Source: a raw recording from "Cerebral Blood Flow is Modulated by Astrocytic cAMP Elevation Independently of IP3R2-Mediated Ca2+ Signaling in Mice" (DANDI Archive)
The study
Astrocytes wrap the brain's blood vessels. The authors ask whether a rise in astrocyte cAMP changes vessel diameter in mouse cortex, and whether this needs calcium release through the IP3 receptor IP3R2. Other recordings use a light-driven cAMP-making enzyme (bPAC), IP3R2 knockouts or whisker stimulation.

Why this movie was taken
It is one of several startle-session recordings, collected as a comparison; it was not chosen for what it shows and may be uneventful. An awake female mouse, 16 weeks, expresses Pink Flamindo in astrocytes (Mlc1-driven; brighter when cAMP rises). A one-photon macroscope views the cortex of both hemispheres from above; vessels are dark and single cells are not resolved. Left: fluorescence. Right: smoothed brightness change from the first 16 s (mid-grey none, white brighter, black dimmer; ±4.3% full range). The clip covers 0 to 119.2 s in 150 frames, 0.8 s apart, each averaging 4 raw frames; it is an excerpt (raw frames 601-1200 of 7440). Startle times are not stored; one probably falls near 24 s. Small sideways shifts were corrected, bleaching was not. Blood volume, movement and bleaching also alter brightness, especially near large venous sinuses. Scale not recorded; the view may be rotated or mirrored.

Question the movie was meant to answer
Does astrocyte cAMP signal change across the cortex around a startle, and if so when, where and in which direction?

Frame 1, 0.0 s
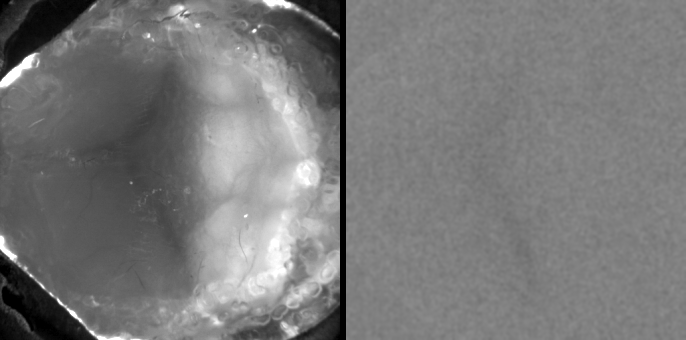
Astrocytes tile the cortex, and their endfeet wrap its vessels. An arousing stimulus such as a startle makes locus coeruleus axons release noradrenaline across the cortex. In other work, noradrenaline acts on astrocytes through α1 receptors, which raise calcium via IP3, and β receptors, which drive adenylyl cyclase to make cAMP. Pink Flamindo reports the cAMP arm: it brightens as cAMP binds. Because single cells are unresolved here, each point pools many astrocytes and their processes with the blood overlying them, which absorbs light. The test is whether a startle shifts this pooled signal, when, and in which direction.

For now the astrocytes are near a resting cAMP level. The change map is almost uniformly mid-grey, as expected inside its own 16 s reference period, so this shows stability, not absolute cAMP. A very faint dimming follows the dark oblique band bordering the brighter tissue. That band is probably a large venous sinus, so slightly more blood there, or slight movement, explains the dimming better than falling cAMP. The strong resting difference between the dim expanse and the bright, vessel-crossed lobes probably reflects sensor expression, tissue type or overlying bone and blood, and cannot be read as a cAMP difference.

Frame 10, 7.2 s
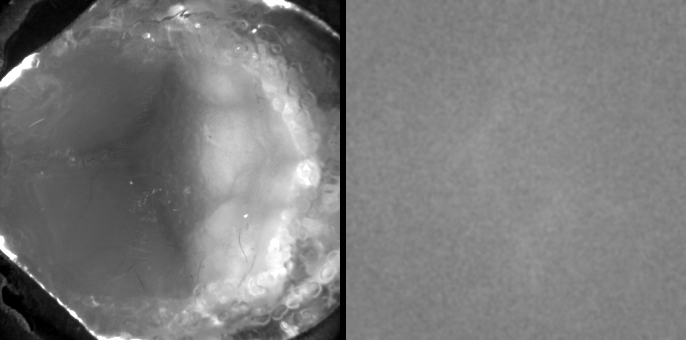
The brain's blood volume is probably swinging slowly, while the astrocytes show no lasting shift in Pink Flamindo signal. A faint patch near the point where the dark venous bands meet brightens by about 0.3% at 2.4-3.2 s, then fades within a couple of seconds. A broader change follows: by 7.2 s the venous bands are about 0.4-0.6% above the reference, the bright lobes about 0.3% and cortex away from the bands 0.1-0.2%, whereas the surface outside the brain does not change.

This reversal from the starting dimming is largest over the vessels, so it supports the blood-based reading. Slightly less blood in a sinus absorbs less light and lets more sensor fluorescence through, and less blood in small vessels would do the same across the tissue. The unchanged surroundings argue against a lamp fluctuation. In awake mice, breathing, posture and spontaneous changes in vessel tone can all shift blood volume over seconds. A small cAMP change is not excluded, but it would not readily explain why the gain is greatest along the veins. These swings are the background that any startle response must exceed.

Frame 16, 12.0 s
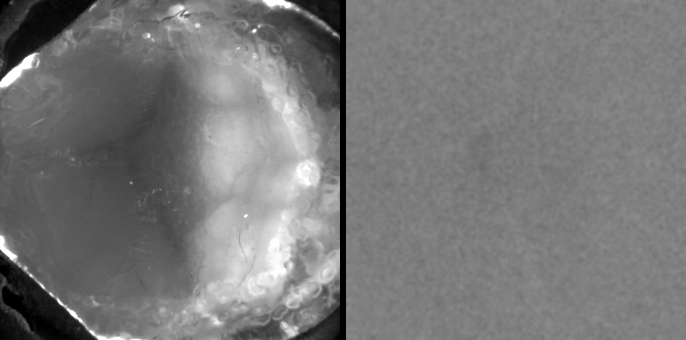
The astrocytes still give no localized, sustained cAMP response, and the venous bands remain the most changeable tissue. One oblique band carries a thin brighter streak, clearest at 9.6 s and faintly visible until 11.2 s. By 12.0 s it has faded, and a small, weak dim patch, about 0.3% below reference, appears near where the bands meet, in the region that brightened briefly at 2.4-3.2 s.

A streak this narrow, aligned with the vessel, probably reflects a slight change in the sinus's blood content or width, or a small brain movement across its edge. The later dimming would fit venous blood refilling, but one faint frame cannot establish that.

The rest of the brain also gives back its earlier gain, cortex falling from about 0.2% above reference to 0.1% below, while the surface outside the brain stays level. A loss that undoes a rise points to returning blood volume more than to bleaching or falling astrocyte cAMP. The resting signal therefore drifts by a few tenths of a percent, so a later slow change of that size would need cautious reading.

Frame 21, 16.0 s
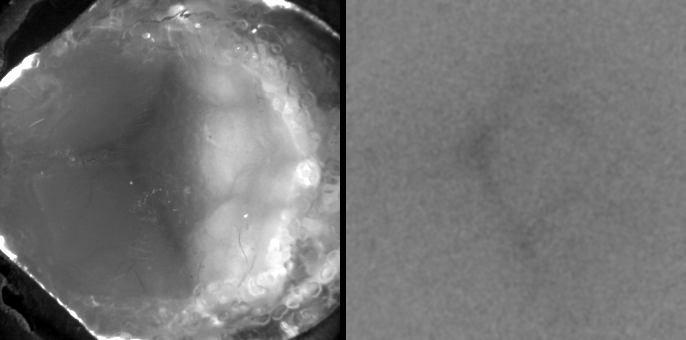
The large veins are probably filling with blood, while the astrocytes still show no cAMP rise. Dimming at the junction of the venous bands deepens step by step, from about 0.3% at 12.0 s to 0.55% by 13.6 s and 0.9% at 16.0 s, when it extends along both oblique bands. Weaker dimming also appears along the dark vessels crossing the brighter tissue. This growth over successive frames sets it apart from the earlier flicker, though it remains below 1%.

A pattern that traces veins and sinus together favours more blood absorbing the light over falling astrocyte cAMP. Spontaneous arousal, a small movement or a breathing change could increase venous volume, but the mouse's behaviour is not visible; slight brain displacement also remains possible. The change precedes the probable startle near 24 s, so it is best treated as spontaneous. The bright lobes dim by about 0.4% and cortex by 0.15-0.2% over the same seconds, so small vessels probably fill as well.

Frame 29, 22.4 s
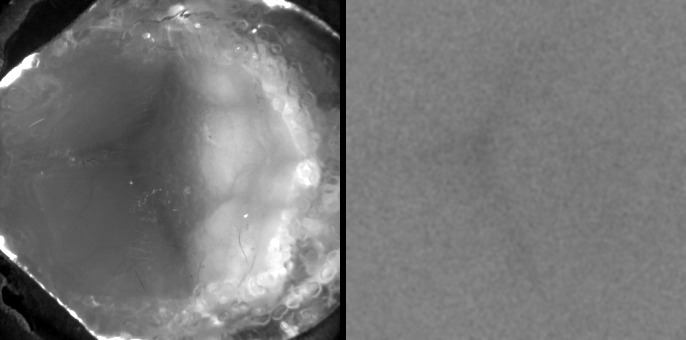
The venous system passes its spontaneous peak of filling and partly empties again, while the astrocytes show no detectable cAMP rise. Dimming is strongest around 16.0-18.4 s, about 0.7-0.9% at the junction and along both oblique bands, with a fainter third limb along the midline. It then fades gradually, but at 22.4 s roughly half remains, about 0.55% at the junction and 0.3% along the limbs. Branches across the bright tissue also lose contrast.

This forked pattern resembles the superior sagittal sinus meeting the two transverse sinuses. If so, the bright lobes beyond the fork are probably cerebellum or midbrain rather than cortex, though orientation is not recorded.

A change that follows the drainage tree and relaxes over several seconds fits extra blood draining away better than cAMP falling and recovering only beside the sinuses. Slight brain movement remains possible. Cortex is back within 0.1% of its reference and the lobes are about 0.2% below theirs, so the astrocytes approach the probable startle with a nearly flat signal. Recovery is incomplete, so residual venous dimming should not be credited to the startle.

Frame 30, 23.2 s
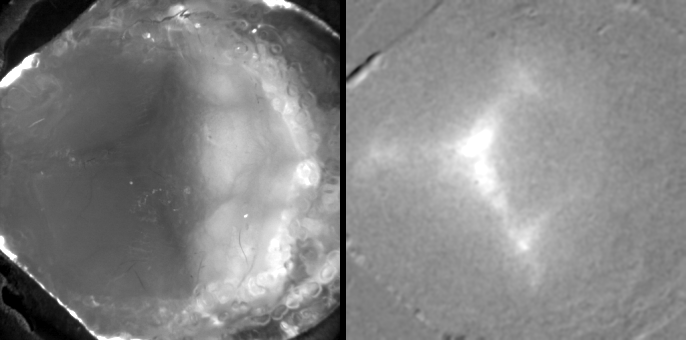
The mouse has probably just been startled: blood appears to leave the dural sinuses, or the brain shifts beneath them, faster than astrocyte cAMP would be expected to change. Within a single 0.8 s step, the residual venous dimming flips to strong brightening, reaching the map's +4.3% limit at the junction and spreading down both oblique limbs, with a weaker extension along the midline. The sinuses of four other mice in startle sessions jolt in the same step of the schedule, which supports a startle here.

In other work, the large veins draining to the sagittal sinus lose haemoglobin within seconds of a mouse starting to run, before cortical blood volume rises (PMC11931294). Bracing that compresses or drains the sinuses might act similarly. Paired light and dark edges at the implant border show a real but tiny shift of the head, far smaller than the sinuses are wide; because the implant is fixed to the skull, they say little about brain movement inside it.

Cortex away from the veins brightens by about 0.6-0.9% and the bright lobes by about 1%, while the surface outside the brain stays level, so a lamp change is unlikely. Adenylyl cyclase signalling typically builds over seconds, so any noradrenaline-driven cAMP rise should emerge later, across the parenchyma, and outlast this venous change.

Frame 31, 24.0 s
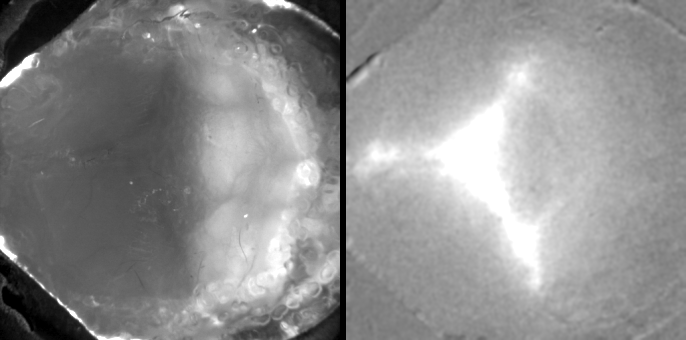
The dural sinuses are probably still losing blood, and the emptying now involves most of the visible drainage tree. Brightening at the map's limit, +4.3% or more, fills a wedge at the confluence and runs down one oblique limb; the other oblique limb and the midline brighten more patchily, at about 3.5-4%. A faint branch leaving the lower limb across the brighter tissue brightens too.

The saturated area grows about eightfold while the paired edges at the implant border hardly change, weaker on one side and stronger on another. This makes simple sideways displacement a poor explanation, and favours less absorbing blood, perhaps from sinus compression or faster outflow during bracing. Vertical brain movement could still contribute.

Cortex away from the veins is now about 1-1.5% brighter and the bright lobes about 2%, while the surface outside the brain remains at baseline, so the gain belongs to the brain. Reduced blood volume or scattered light from the sinuses could explain it; an early astrocyte cAMP rise is possible, but about a second after onset it cannot be separated from them.

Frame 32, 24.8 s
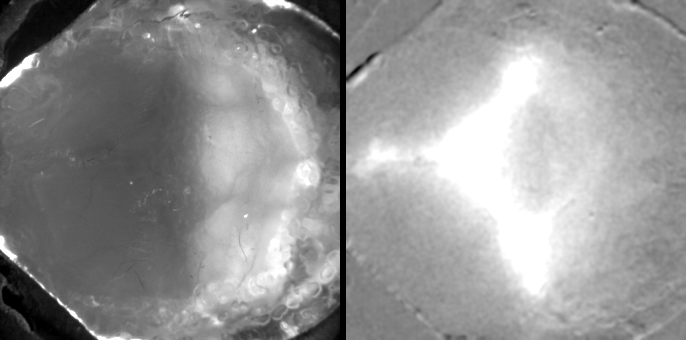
The sinuses are probably still losing blood, and the emptying now reaches limbs that lagged at 24.0 s. Both oblique limbs are at or above the map's limit along most of their visible length, and the midline limb joins the confluence more continuously. Because the map is saturated there, its doubled spread shows that the change is still growing, but not by how much.

The bright lobes beyond the fork gain almost another 1%, reaching about 3%, while a patch of tissue just behind the confluence stands out as darker than its surroundings. Local differences in blood volume, or light spreading from the sinuses, would explain this unevenness more readily than a uniform astrocyte response. Cortex farther from the veins, where a broad noradrenaline-driven cAMP rise should also appear, is about 1.1-1.6% above baseline but has nearly stopped rising.

Fine edges at the implant border reach their strongest, and a small vessel shows them too, so movement continues. An early cAMP contribution remains possible but cannot be isolated.

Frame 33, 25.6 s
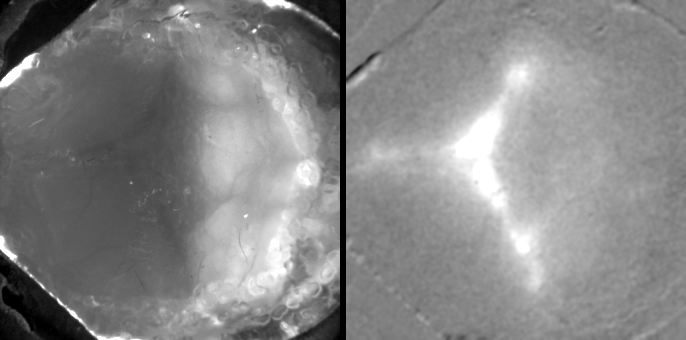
Blood is probably refilling the dural sinuses as the bracing or brain shift that emptied them eases. Within 0.8 s, the broad saturated brightening shrinks to a narrow core at the confluence and a few bright spots along one oblique limb. The midline limb and the far ends of both oblique limbs fade well below the map's limit, and the dark sinus bands regain contrast in the fluorescence view. The uneven remnant suggests that some segments refill later than others, although residual displacement could also leave such spots.

The bright lobes beyond the fork also lose much of their gain, and the small vessel crossing them almost disappears from the map. Astrocyte cAMP would not be expected to rise and clear this fast, so most of the 24.0-24.8 s tissue brightening was probably blood volume, scattered light or movement. A faint brightening remains in the parenchyma; only its persistence after the sinuses settle could point to cAMP.

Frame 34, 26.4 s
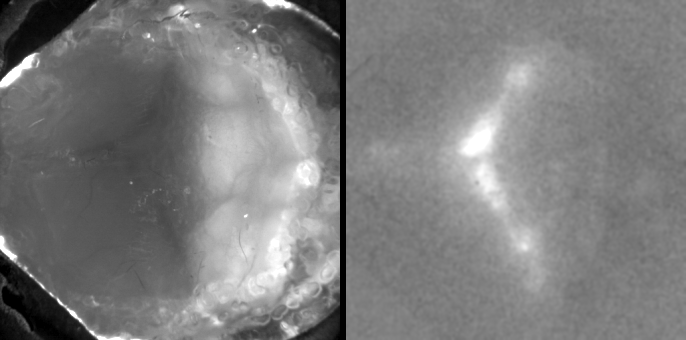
The dural sinuses continue to refill, now with the movement largely over. The paired edges at the implant border have almost vanished, yet both oblique limbs remain brighter than baseline. Lateral displacement alone therefore does not explain the remaining signal, which fits sinuses still holding less absorbing blood than before, though a small lasting change in brain height could contribute. Only a compact core at the confluence still saturates the map. The adjoining oblique limb has fallen below the limit and breaks into patches, while the midline limb has nearly returned to baseline. The confluence may recover last because it emptied most, but saturation hides its true peak.

The faint parenchymal brightening left at 25.6 s has also mostly gone, both in the bright lobes and in cortex away from the veins. It was therefore probably haemodynamic or movement-related rather than early cAMP. About three seconds after onset, astrocytes show no clear, widespread Pink Flamindo rise, although a slower response could still follow.

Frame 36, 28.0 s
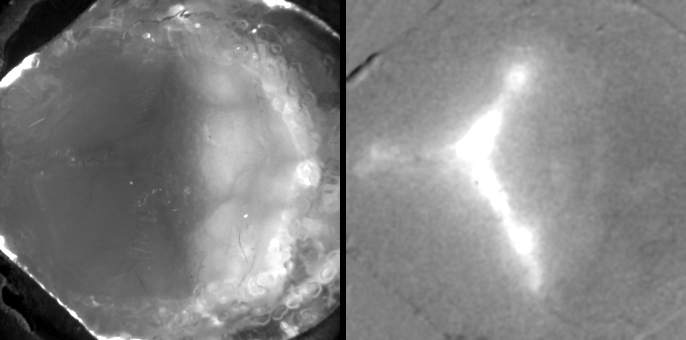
The dural sinuses are probably emptying a second time, in a new bout of bracing or brain movement. The 26.4 s note was premature in calling the movement largely over: it had only paused. Paired edges return at the implant border by 27.2 s, while the sinus signal has barely changed. By 28.0 s the confluence and most of one oblique limb again saturate the map, the other oblique limb brightens more patchily, and the midline limb re-emerges. Movement appearing about one frame earlier fits a bodily action driving blood out, though displacement may add to the signal.

As in the first bout, tissue brightens in step with the sinuses, but much less: between 27.2 and 28.0 s the bright lobes rise from near baseline to about 0.4-0.7% and cortex away from the veins to 0.3-0.4%. A jump this fast, matched to the sinuses, fits lower tissue blood volume, with scattered light adding a halo beside the sinuses. About five seconds after the probable startle, astrocytes therefore show no separable, cortex-wide cAMP rise.

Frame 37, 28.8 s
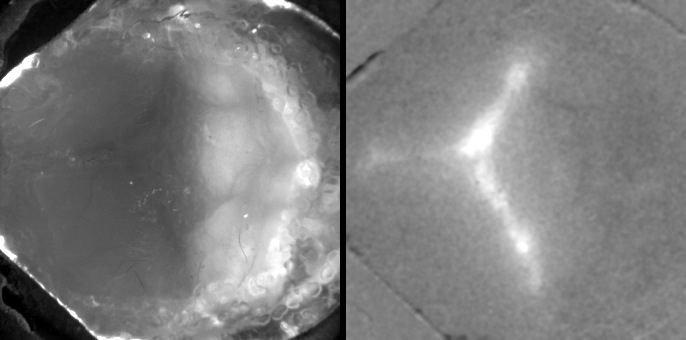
Blood is probably already returning to the dural sinuses, so this second emptying reverses sooner than the first. The oblique limb that saturated the map at 28.0 s falls below the limit along most of its length, keeping one bright spot near its far end, and the saturated area at the confluence shrinks to a compact core. The other oblique limb loses about as much, from roughly 3.6% to 2.6%, and the midline limb falls from 2% to 1.2%. As after the first bout, the confluence recovers last.

Paired edges at the implant border persist, and one lengthens, while the sinus signal falls. Lateral movement and venous brightening are therefore not tightly coupled, though brain displacement may still contribute.

The tissue gain reverses with the sinuses: cortex away from the veins returns to baseline, and the bright lobes fall to about 0.1-0.4% above it, leaving a darker vessel visible across them. So about five to six seconds after the probable startle, astrocytes show no detectable widespread cAMP rise. The near-zero cortex while the sinuses remain 3-4% brighter also shows that light scattered from the sinuses hardly reaches it.

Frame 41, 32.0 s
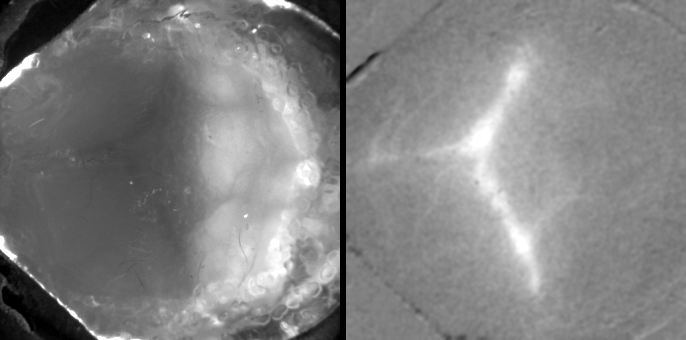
The large veins are probably losing blood again, this time gradually and through smaller tributaries as well. The refilling described at 28.8 s lasted only until about 29.6 s. Brightening then rebuilds along both oblique limbs and, by 32.0 s, the midline limb is sharper, thin branches fan from it across the cortex, and a faint branch crosses the bright lobe beside one oblique limb. Meanwhile the paired edges at the implant border stay unchanged, so sideways movement explains this phase poorly. Lower blood volume fits better, possibly from active constriction, as reported for dural vessels at the onset of running in other work (PMC11931294), or from sustained bracing.

The tissue signal climbs at the same time. From 29.6 to 32.0 s the bright lobes rise from about 0.3% to 0.7% and cortex away from the veins from near baseline to 0.2-0.4%. Eight to nine seconds after the probable startle, this timing would suit a slow astrocyte cAMP rise. However, the brightened branches show that blood is changing too, so lower tissue blood volume could account for it.

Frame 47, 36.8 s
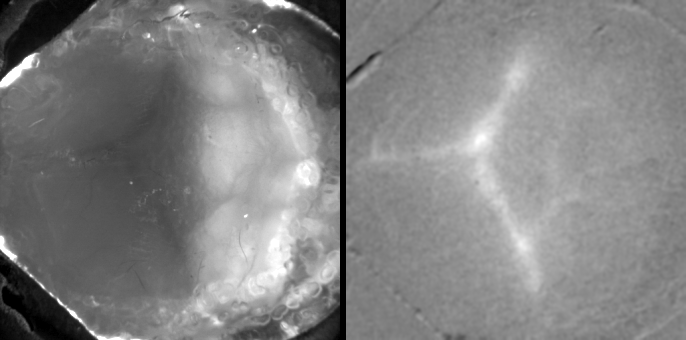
The dural sinuses are probably refilling slowly, while brain tissue on both sides of them keeps brightening. The rebuilt venous brightening peaks around 32.0-32.8 s, then declines over about four seconds, unlike the abrupt reversal at 25.6 s. By 36.8 s only a small core at the confluence is near the map's limit, and the oblique limbs are dimmer and narrower. The midline limb changes less, and the branch crossing the bright lobe, sharpest at 32.8-34.4 s, remains visible though fainter.

The main paired edge at the implant border weakens sharply at 35.2-36.0 s without the veins returning to baseline, then reappears at 36.8 s without re-brightening them. Lateral displacement therefore explains little of this phase; relaxing vessel tone or easing venous compression fits better.

The bright lobes rise to about 1% and cortex away from the veins holds at 0.3-0.4%, above its range before the startle, although the sinuses are dimming. Spread light from the sinuses therefore explains it poorly. About 13 s after the probable startle, Pink Flamindo may be reporting an early astrocyte cAMP rise, but small veins still visibly hold less blood, so lower tissue blood volume remains at least as likely.

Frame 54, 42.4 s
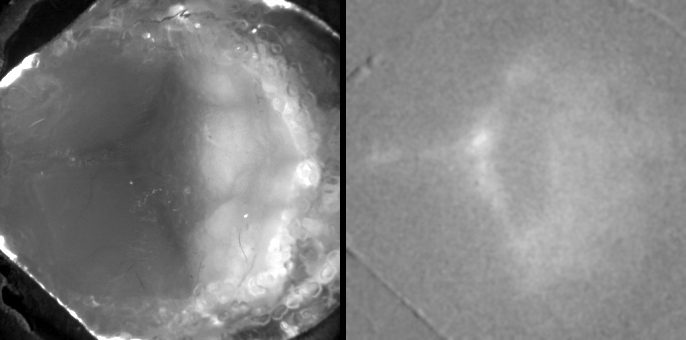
The astrocytes may now be showing a slow cAMP rise, strongest in the bright lobes beyond the fork, probably cerebellum or midbrain. As the sinuses refill, the diffuse brightening of these lobes, climbing since about 30 s, goes from about 1% at 36.8 s to 1.4% by 40.8 s and levels off. It outlasts the thin venous branch there, which is sharp at 37.6 s and lost by 40.0 s. The darker strip between confluence and lobes instead falls slightly, in step with the sinuses, so light spreading from them explains the lobe signal poorly.

A build-up over some 10 s without a vein-like shape would suit β-receptor-driven cAMP; in other work, prolonged noradrenergic axon stimulation raised astrocyte cAMP to a peak after 30-40 s, but a startling air puff gave no significant rise in auditory cortex (PMC6981284). Lower blood volume in capillaries and arterioles could look the same. Cortex away from the veins holds a smaller gain of about 0.4%, so the change is widespread but uneven.

The oblique limbs fade most, especially distally, while the confluence again recovers last.

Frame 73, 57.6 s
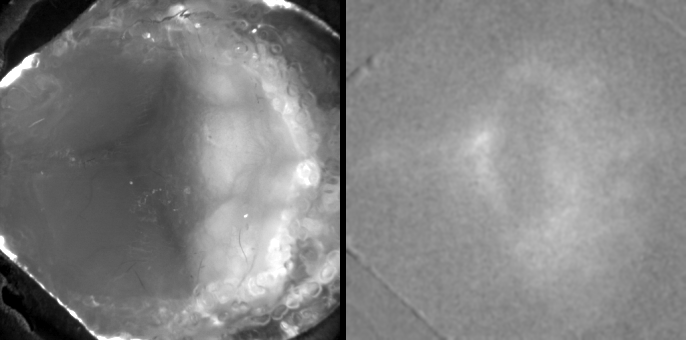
The astrocytes in the bright lobes may be holding a modest cAMP rise while the sinuses refill slowly. The midline limb fades to a faint trace of about 0.8-0.9%, and the distal oblique limbs dim too. The confluence stays near 2% from about 49.6 s, half its gain at 32 s, and the adjoining oblique limb near 1.8%. Slow venous recovery could leave this, as could a small lasting shift in brain position.

The lobe signal stays at about 1.2-1.7% without clearly growing. This persistence, while the distal veins decline, fits Pink Flamindo reporting slowly cleared cAMP. However, the signal becomes patchier, strongest in one lobe beside the distal oblique limb, and at 55.2 s it shows curved streaks resembling vessels. That weakens the 42.4 s argument from its lack of vein-like shape: reduced blood volume in local vessels may contribute substantially.

Cortex away from the veins also remains above baseline, dipping to 0.2-0.3% near 53.6 s and regaining 0.4% by 57.6 s, about 34 s after the probable startle. Lobes and sinuses share this dip and recovery, so at least the faster fluctuations are probably blood volume.

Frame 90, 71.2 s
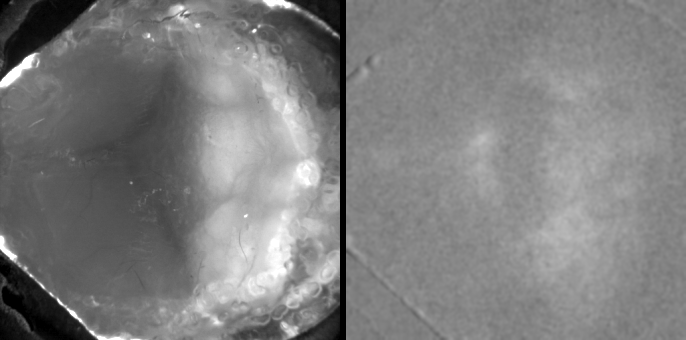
The dural sinuses keep refilling slowly, while the tissue brightening begins to decline with them. The confluence falls from about 2% at 64.0 s to 1.3% at 71.2 s, and the remnant along the adjoining oblique limb shortens. This slow fading makes the lasting brain shift suggested at 57.6 s less likely.

The lobe signal has now lasted about 40 s. It is highest around 60-64 s, at roughly 1.4-1.8%, then falls to 0.9-1.5% by 71.2 s. A curved streak near the oblique limb, visible at 60.0-62.4 s, is gone by 66.4 s, and the brightening withdraws somewhat from the sinus edge, yet a broad diffuse component remains. Local vessels therefore probably supplied part of it. The rest fits slowly cleared cAMP, but a lasting fall in capillary blood volume is not excluded.

Cortex away from the veins falls over the same seconds, from about 0.4% to 0.2%, still above baseline about 47 s after the probable startle. Because cortex, lobes and sinuses fall together, returning blood probably explains much of this step.

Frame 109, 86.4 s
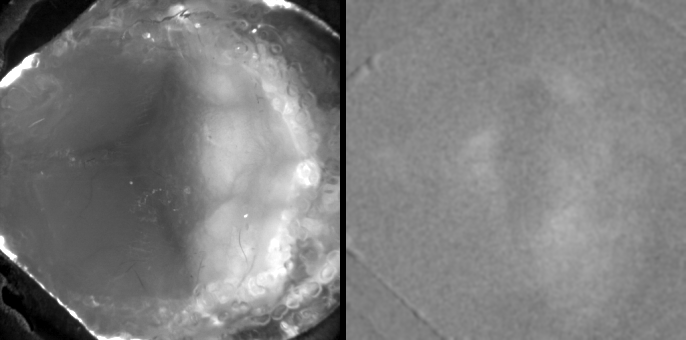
The astrocytes in the bright lobes may be slowly returning toward resting cAMP, with no new response visible. The diffuse Pink Flamindo brightening weakens gradually over these 15 s, most clearly in the middle lobe, which falls from about 1.0% to 0.6%; by 86.4 s it is best seen in the lobe beside the distal oblique limb, still near 1.2%. A decline over tens of seconds would suit phosphodiesterases clearing cAMP, but recovering capillary blood volume or bleaching would look similar.

The dural sinuses have not finished refilling, or the brain has not fully resettled. The confluence keeps a small, wedge-shaped brightening with a short stub of one oblique limb, fading from about 1.3% to 1.0%. The strip between confluence and lobes looks dark beside them but is still about 0.25% above its starting level, so it has lost most of its gain rather than dimmed.

About a minute after the probable startle, cortex away from the veins keeps a small gain of about 0.2%, with a brief rise to 0.3% near 78 s that the lobes and sinuses share. That shared timing again suggests blood volume.

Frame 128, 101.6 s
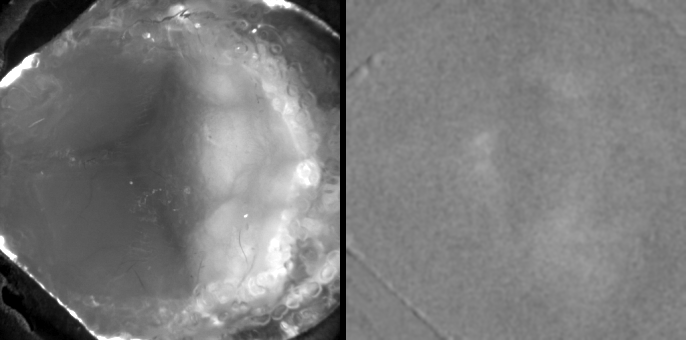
The astrocytes in the bright lobes are probably still moving back toward their starting cAMP level, if cAMP caused their brightening at all. After a slight, brief strengthening near 88.8 s, the signal drops quickly between 90.4 and 92.8 s, the middle lobe from about 0.7% to 0.3%. By 101.6 s the lobes are about 0.3-0.7% above their start, most in the lobe beside the distal oblique limb. They also lose contrast against neighbouring tissue, so uniform bleaching alone does not explain the decline. Phosphodiesterases clearing cAMP would fit the slow trend, but the quick drop also appears in cortex and along the oblique limbs, which fits vessels refilling with blood.

The confluence fades more slowly, from about 1.0% to 0.7%, and keeps a fairly sharp edge at 96.8-99.2 s. Incomplete refilling would explain this; a small lasting shift in brain or sinus position remains possible.

Cortex away from the veins falls from about 0.25% to less than 0.1% above its start by 101.6 s, about 78 s after the probable startle, so its small gain has nearly gone.

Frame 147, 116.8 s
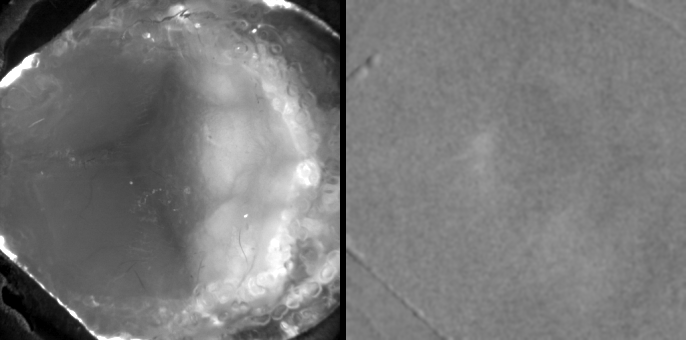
Blood volume is probably still making small swings, while the astrocytes in the bright lobes show no renewed cAMP response. The brightening at the confluence weakens from about 0.7% at 106.4 s to 0.4% at 112.0 s, then is back near 0.7% by 113.6 s and persists at 116.8 s, with a faint streak toward the midline limb. This reversal fits fluctuating venous filling better than a lasting positional shift, although small reversible brain movements remain possible.

The tissue behaves differently. The lobe beside the distal oblique limb holds about 0.5-0.7% at 104.0-112.0 s, even as the confluence fades, then drops to about 0.3% by 116.0 s, just as the confluence recovers. The other lobes and cortex dip in the same seconds, the middle lobe to about 0.2% below its start. Light spreading from the confluence therefore does not explain the lobe signal. A fall this quick and widespread suggests small vessels filling more than cAMP being cleared.

Cortex away from the veins is within 0.1% of its starting level, so about 93 s after the probable startle no cortical rise remains, although uncorrected bleaching could hide a small one.

